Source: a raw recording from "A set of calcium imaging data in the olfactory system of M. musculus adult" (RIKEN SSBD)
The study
In vivo two-photon GCaMP imaging of olfactory sensory neurons, their axon terminals in glomeruli, and mitral/tufted (M/T) cells, comparing activity during nasal airflow and during odors at several dilutions.

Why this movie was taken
It is one trial of a concentration series that includes valeraldehyde and benzaldehyde at several dilutions and blanks. The mouse is alive and tracheotomized, with artificial sniffing, one cycle per 0.6 s (inferred). The indicator is GCaMP3 in M/T cells, probably their dendrites in glomeruli (inferred). The odor, valeraldehyde 1:100, is read from the file label. Stimulus times were not recorded; onset near 55 s is inferred from sampled trials of the series, and the offset is unknown. Both panels show the same 437 x 24 µm strip (0.66 µm per pixel, enlarged 3x). Top: fluorescence, gray, lightly smoothed. Bottom: dF/F against the 48-53 s mean, 4 µm blur: black no change, red +30%, yellow +80%, white +150% or more, blue -25%, cyan -50%. The 207 frames, 0.106 s apart, each average 3 scans and cover 48.0-69.9 s of a 73 s recording. No motion or bleaching correction; detector offset not subtracted.

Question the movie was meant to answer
Does M/T fluorescence change during this odor trial, and if so where along the strip, when and in which direction?

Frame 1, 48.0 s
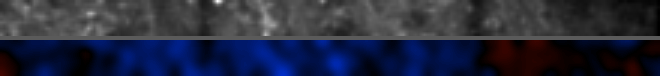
Mitral and tufted (M/T) cells are the output neurons of the olfactory bulb. Each typically sends one apical dendrite into a single glomerulus, where its tuft receives glutamate from sensory axons that share one odorant receptor. Periglomerular and short-axon cells there can restrain or silence it. GCaMP3 reports calcium entering these dendrites during synaptic drive and spiking, smoothed over hundreds of milliseconds. The mottled fluorescence, with a few bright points and darker gaps, fits dendritic neuropil spanning more than one glomerulus, the gaps probably being borders or vessels.

Artificial sniffing draws air through the nose every 0.6 s, and because sensory neurons also respond to airflow, M/T cells may be rhythmically active without odor. Valeraldehyde, expected near 55 s, will test whether these dendrites are excited, inhibited or unaffected at each place.

For now the cells are in their pre-odor state, and that state is not flat. Calcium over most of the strip sits modestly below its own 48–53 s average, while a patch beyond the dark gap, toward the dim end, sits slightly above it. This could be a trough in sniff-coupled or spontaneous activity, but a small tissue shift could look similar, and one frame cannot separate them. It is not odor inhibition.

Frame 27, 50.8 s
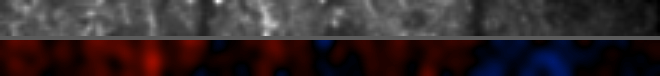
The M/T dendrites are still in their pre-odor state, and that state is rhythmic: calcium rises and falls about once every 0.6 s, the artificial sniff period, by roughly 10–25% from trough to peak. Clean air alone is therefore probably pulsing these cells. In other work, nasal airflow activates sensory axons in about half of all glomeruli and M/T dendrites in about 80% (reviewed in PMC13116878). The low at 48.0 s was one trough of this rhythm; there is no lasting trend.

The groups keep the same beat but not the same timing. Dendrites before the first gap, around the bright process and beside the second gap peak nearly together. The patch beyond the second gap, toward the dim end, pulses more weakly and nearly half a cycle out of step, while the group at the opposite end is only weakly locked. Different sniff phases fit separate glomeruli with their own sensory drive and local inhibition.

Bright landmarks hold their places to within a fraction of a micrometre, too little for a tissue shift to explain opposite signs in neighbouring tissue. An odor response must outlast or exceed these swings.

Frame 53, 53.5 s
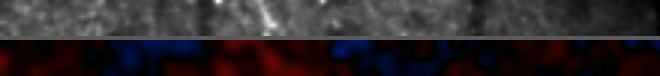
The M/T dendrites are still in their pre-odor state, pulsing with each artificial sniff and returning, with no sustained rise or fall. The high around 51.2 s near the bright process and the fall at 52.1 s, about 10% below average from before the first gap to the second, belong to this rhythm. Similar troughs came at 51.6, 52.8 and 53.3 s, and the bright process is mildly high again now. The dim end is slightly high when the others are low, keeping its nearly opposite phase.

A fall this quick fits GCaMP3 signal decaying between sniffs as airflow-driven input lapses, perhaps helped by periglomerular inhibition. Its spread across the first gap shows that dendrites on both sides share nearly the same sniff phase, so the rhythm alone does not reveal whether that gap is a border. The second gap does separate two phases.

The bright process shifts by a few tenths of a micrometre at most, which can sharpen or blur a thin structure but would not pulse whole groups in different phases. A transient dip here is therefore not odor inhibition.

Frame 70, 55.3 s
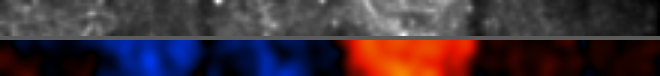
The first clear odor response has begun: M/T dendrites in one compartment are strongly excited. Through 55.2 s they stayed within their sniff-locked swings; by 55.3 s calcium had risen about 35–50% over most of a compartment roughly 75–85 µm wide, ending at the second gap. That width fits a single mouse glomerulus, so valeraldehyde probably activates its sensory axons, whose shared glutamate drives the whole tuft population together. The speed, under one sniff cycle, suggests one inhalation started it. The curved process and neuropil brightened in place while dark spots stayed put, which argues against movement.

The other edge of the response falls near the bright points, with no broad gap there, so the tissue between the two gaps holds more than one unit.

Dendrites before the first gap are about 5–20% low and those around the bright process about 5–15% low. Inhibition from the active glomerulus is possible, but the first area was already low at 55.0 s and troughs of the sniff rhythm were similar, so persistence must decide. Beyond the second gap, activity remains near baseline.

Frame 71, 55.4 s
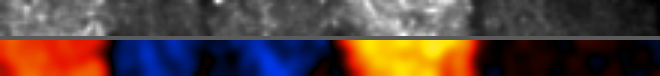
A second M/T dendritic group has now joined the response. At the end of the strip opposite the dim end, calcium jumped from baseline to roughly 30–45% above it in about 0.1 s. The first group has meanwhile climbed to about 60–80%, within nearly the same edges. Two separated groups rising one after the other fit two glomeruli whose receptors both bind valeraldehyde. The lag may reflect lower receptor sensitivity, later odor arrival or stronger local inhibition, though differences in baseline or GCaMP3 level could also shift the apparent start. Both probably belong to the same inhalation. In a blank trial of this series the end group also rises at this time, but only by about 10–20%, so a small part of its response may come from the airflow or residual odor.

The new response stops sharply, near 70 µm, where bright neuropil gives way to dimmer tissue, well before the first gap, so the tissue before that gap is not one group.

Between the active groups, dendrites remain about 10–20% low. Lateral inhibition would fit, but the dip is still within the baseline range. Beyond the second gap, calcium stays near baseline, so excitation is selective.

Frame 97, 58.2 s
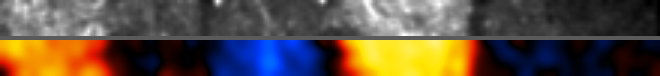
The M/T dendrites now show three kinds of odor response: excitation, suppression and a change in sniff timing. The compartment beside the second gap reached about 100% at 56.4–56.5 s and has since pulsed with each sniff while declining, with peaks now near 85%. The end group peaked near 105% at 56.1 s, then swung between about 55–60% and 80–85% every 0.6 s. Sensory drive is thus probably renewed at each inhalation. The two groups peak about 0.2–0.3 s apart, so they are driven at different sniff phases. Before odor the compartment beside the second gap beat together with its neighbours around the bright process; it now peaks about a third of a cycle earlier, so odor changes spike timing as well as amount.

Dendrites between the first gap and the active compartment have stayed about 10–20% low on average, up to 30% at the bright process, for nearly 3 s, and their sniff rhythm shrank from about ±8% to ±2%. No such drop occurs in a blank trial. This is real suppression, by GABAergic interneurons or by weaker sensory glutamate, which accompanies most M/T suppression elsewhere (PMC8059884).

Dendrites before the first gap recovered, with brief sniff peaks near 17% at 56.2 and 56.8 s, so that gap is a functional border. Beyond the second gap mean calcium barely changed, but the small sniff rhythm disappeared.

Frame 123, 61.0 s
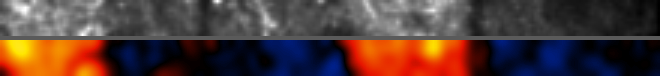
The two excited M/T groups both pulse with every sniff while slowly losing strength, so the drive is rhythmic and fading in each. Averaged over whole cycles, calcium beside the second gap fell from about 75% to 50% and in the end group from about 60% to 45%. The end group’s swings, such as about 75% at 59.1 s, 38% at 60.0 s and 51% at 60.9 s, are single sniff cycles of 0.6 s, not a slower rhythm. The two still peak about 0.2–0.3 s apart, so valeraldehyde drives them at different phases of the same inhalation. Sensory adaptation or presynaptic inhibition could explain the shared decline; odor offset seems unlikely while both are still being driven.

Suppression past the first gap is easing gradually, from about 15% to 8–10% low on average, while small sniff pulses of about ±4% return. The near-baseline value at 60.8 s was one such peak, and the dendrites dipped again by 61.0 s. Fading lateral inhibition or recovering airflow drive would fit. Dendrites before the first gap dipped to about 8% below baseline at most. Beyond the second gap, calcium has drifted about 5% below baseline and the sniff rhythm remains absent.

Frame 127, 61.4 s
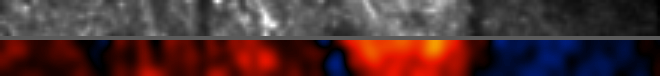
The M/T group at the end opposite the dim end has lost nearly all its excitation. Its calcium fell steadily from about 50% above baseline to about 6% in 0.4 s, missing the sniff peak that was due, while the group beside the second gap rose to about 50% at 61.1 s and then eased to about 30%. So steep and complete a fall suggests that sensory drive to this glomerulus has stopped, leaving mainly GCaMP3 decay. Odor offset is a likely cause: other trials of this series, including a blank, also change abruptly between about 61.0 and 61.5 s. The group still pulsing would then be outlasting the odor.

Dendrites from this group’s inner edge through the bright process were still low at 61.1 s, by about 7–13%, more at the process itself. At 61.4 s they jumped to roughly 10–15% above baseline, the largest rise there since suppression began. Release from suppression together with fresh sniff-driven input fits best, since both sides of the first gap rise at once; slight movement may sharpen the bright process but is too small to explain the whole rise. Dendrites beyond the second gap stay about 5% low.

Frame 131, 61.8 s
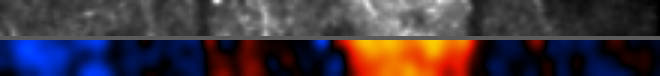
The M/T group at the end opposite the dim end has swung from excitation into suppression, while the group beside the second gap has been driven again. The first kept falling smoothly, crossing baseline near 61.5 s and reaching about 15–20% below it by 61.8 s, within the same sharp inner edge, so this is probably the same glomerular tuft population. GCaMP3 decay alone would stop at the resting level; going lower means pre-odor activity has also been lost. Feedback inhibition from periglomerular or granule cells could do this, as could weaker tonic or airflow-driven input from the sensory axons.

The other group dipped to about 20% at 61.5 s, then rose to about 50–55% by 61.7 s. That is its next sniff pulse. It does not show that odor is still present: if the odor ended near 61.3 s, as the common step in this series suggests, lingering odor in the nose or persistent sensory firing could keep airflow pulses effective here.

Between the groups, dendrites peaked at about 15–18% at 61.5 s and fell back near baseline by 61.7 s, now pulsing with the sniffs again at nearly their pre-odor strength. Beyond the second gap, one thin process begins to brighten.

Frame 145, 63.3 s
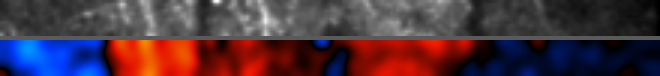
M/T dendrites between the end group and the first gap have fired a strong burst. Their calcium swung with the sniffs between about 6% below and 14% above baseline until 63.1 s, then reached roughly 35% on average, up to 50% locally, at 63.2–63.3 s, beyond any pre-odor swing here. The rise fills about 55 µm with sharp edges, as one glomerulus would, so these dendrites are not simply non-responders. Fresh sniff-driven input or release from inhibition could explain it, but it must persist to count as a lasting response.

The group beside the second gap peaked at about 60% at 62.3 s and 57% at 62.8 s, falling to about 20–25% between. Peaks 0.6 s apart show strong sniff coupling, now about ±17%. It beats in antiphase with the dendrites around the bright process, with which it was in step before odor, so odor has left it with an altered sniff phase.

The end group has levelled at about 25% low, and its sniff pulses have vanished while its neighbours keep theirs. Real loss of activity, not movement, explains this best. Beyond the second gap, one thin process rose about 10% above its surroundings from 61.6 s and is fading, probably a single dendrite or axon excited near odor offset.

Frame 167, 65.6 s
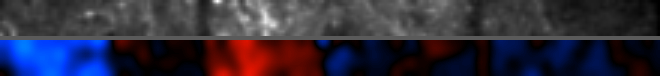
The M/T group beside the second gap is losing its excitation one sniff at a time, while suppression of the end group persists. Successive calcium peaks fell from about 50% at 63.5 s to 38% at 64.1 s, 30% at 64.6 s and 22% at 65.3 s, each separated by a trough, the last now at baseline. Shrinking pulses fit a sensory drive that fades after the odor, as receptors clear or adapt, while airflow keeps its rhythm. Each fall within a cycle is no faster than the end group’s own decline after 61 s, so GCaMP3 decay between sniffs is enough to explain it.

The dendrites before the first gap dropped to about 6% by 63.6 s, burst again to about 26% at 64.4 s, then faded to baseline. Their response is therefore a few strong sniff-locked bursts, not a lasting rise. The bright-process compartment is about 16% high at this moment, which is the peak of its regular sniff pulse; its average over a cycle is only a few percent above baseline.

The end group has stayed about 24% low throughout, within the same edge and without sniff pulses, so its loss of activity is sustained and probably outlasts the odor.

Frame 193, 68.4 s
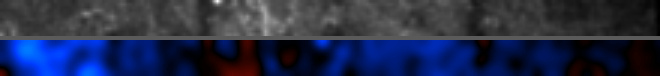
Odor-evoked excitation is now gone from the M/T dendrites, while suppression of the end group persists. Beside the second gap, the last weak sniff peaks reached about 12% at 65.8 s, 4% at 66.4 s and 0% at 67.1 s, and calcium has sat roughly 10–15% low since 67.8 s, with its sniff rhythm shrinking to about ±2%. The drive fades and then falls below its pre-odor level, including the airflow-driven part. Residual inhibition or a weakened sensory input would do this. General bleaching is unlikely, since a blank trial shows no such fall over the same seconds.

The end group remains about 20–25% low with its inner edge unchanged, nearly 7 s after crossing baseline, and still barely pulses. Neighbouring dendrites rise and fall without it, so lasting inhibition or reduced tonic input is likelier than any imaging drift.

Dendrites around the bright process, and more weakly those before the first gap, have pulsed every 0.6 s throughout, with peaks of about 15% at 66.8 s and 20% at 68.0 s and troughs near 5% below baseline. This is their ordinary airflow-driven rhythm, back at pre-odor strength, rather than a late odor response. Beyond the second gap calcium stays about 4% low, without its pre-odor rhythm.

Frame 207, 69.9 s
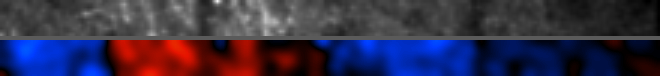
The M/T dendrites end the movie with both formerly excited groups below their pre-odor calcium, while those between them pulse. The end group stays about 20% low. The group beside the second gap has deepened to about 17% low and has now been below baseline for over 2 s, filling much the same territory it filled when excited. Both have nearly lost their sniff pulses, so what is missing is activity, not just brightness; lingering inhibition or weakened tonic and airflow-driven input after strong drive would explain it.

The dendrites between them, on both sides of the first gap, rose near 68.6, 69.2 and 69.8 s and fell in between. The 0.6 s spacing is the artificial sniff period, and a blank trial shows the same steady pulses, so airflow drives them without odor. Breathing movement is an unlikely source, because tissue on either side is in the same focus and does not pulse. The last rise, about 20% before the gap, is one strong sniff-locked burst and is unproven as odor-related.

Valeraldehyde therefore probably excited two compartments, each then suppressed, and changed or silenced the sniff rhythm around them. The odor probably ended near 61.3 s, judged from steps shared by several trials.

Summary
Each glomerulus relays one receptor's sensory input to mitral and tufted (M/T) dendrites, while local interneurons limit their output. GCaMP3 reports the resulting calcium. From 48 to 55 s, calcium pulsed every 0.6 s, the artificial sniff period, by 10–25% trough to peak, with a different phase beyond the second gap; airflow alone probably drives this. At 55.3 s, dendrites across 75–85 µm beside the second gap rose 35–50%. The end group, opposite the dim end, followed by 55.4 s. Both reached roughly 100%, probably as two glomeruli driven by valeraldehyde, and both kept pulsing, 0.2–0.3 s apart. Dendrites between the first gap and the active compartment stayed about 10–20% low on average until about 61.2 s, easing gradually.

Near 61.3 s the state switched, probably at odor offset. The end group fell through baseline and stayed about 20–25% low, without pulses, to the end. Suppression past the first gap ended. The group beside the second gap pulsed on with shrinking peaks, reached baseline near 66 s, and was 17% low at 69.9 s. Dendrites between them returned to sniff pulses, with a few strong bursts before the first gap. Beyond the second gap, the weak sniff rhythm vanished at odor onset, calcium settled about 4% low, and one thin process brightened briefly from 61.6 s.

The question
Yes, M/T fluorescence changes, and the change depends on place and time. Two compartments increase from 55.3–55.4 s: the end group until about 61.4 s, the one beside the second gap until about 66 s. Both then decrease. Dendrites past the first gap decrease from 55.3 to 61.2 s; those before it show brief bursts but no sustained response. The frames at 48.0, 55.3, 58.2, 61.4, 63.3 and 69.9 s show this sequence.

The answer is clear for the two increases, the decrease between them and the later reversals. Tissue jitter is below half a micrometre, and a blank trial shows no comparable fall, so movement or bleaching is an unlikely cause. That blank does show a 10–20% rise in the end group, and the preceding benzaldehyde 1:8100 trial drives it strongly, so a small part of its response may be airflow or residual odor. Beside the second gap the blank stays flat until 61 s, and both groups respond less to weaker valeraldehyde, which supports attribution to the odor. Stimulus times were not recorded; an end near 61.3 s is inferred from steps at 61.0–61.5 s in several trials.

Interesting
1. The end group reverses from excitation to suppression within the same sharp edge while its neighbor remains excited for about 4 s. This could mean strong delayed inhibition, or lost tonic and airflow input, in one glomerulus. I am confident of the reversal, unsure of the cause. Timed odor, glutamate imaging of sensory input and local GABA-receptor block would separate these.

2. Dendrites past the first gap drop while neighboring groups are excited, lose most of their sniff rhythm, then recover. Lateral inhibition sharpening the odor pattern is plausible, but in other work M/T suppression is nearly always accompanied by reduced glutamate input (PMC8059884). Glutamate imaging here, with periglomerular, short-axon or granule cells silenced in turn, would test it.

3. The group beside the second gap beats with its neighbors before odor, about a third of a cycle earlier during it, and in antiphase afterward, while the phases in a blank trial stay steady. Odor may thus be coded by a shift in sniff phase; I am fairly confident of the shift. Recording airflow and changing the sniff rate and odor independently would show what sets it.

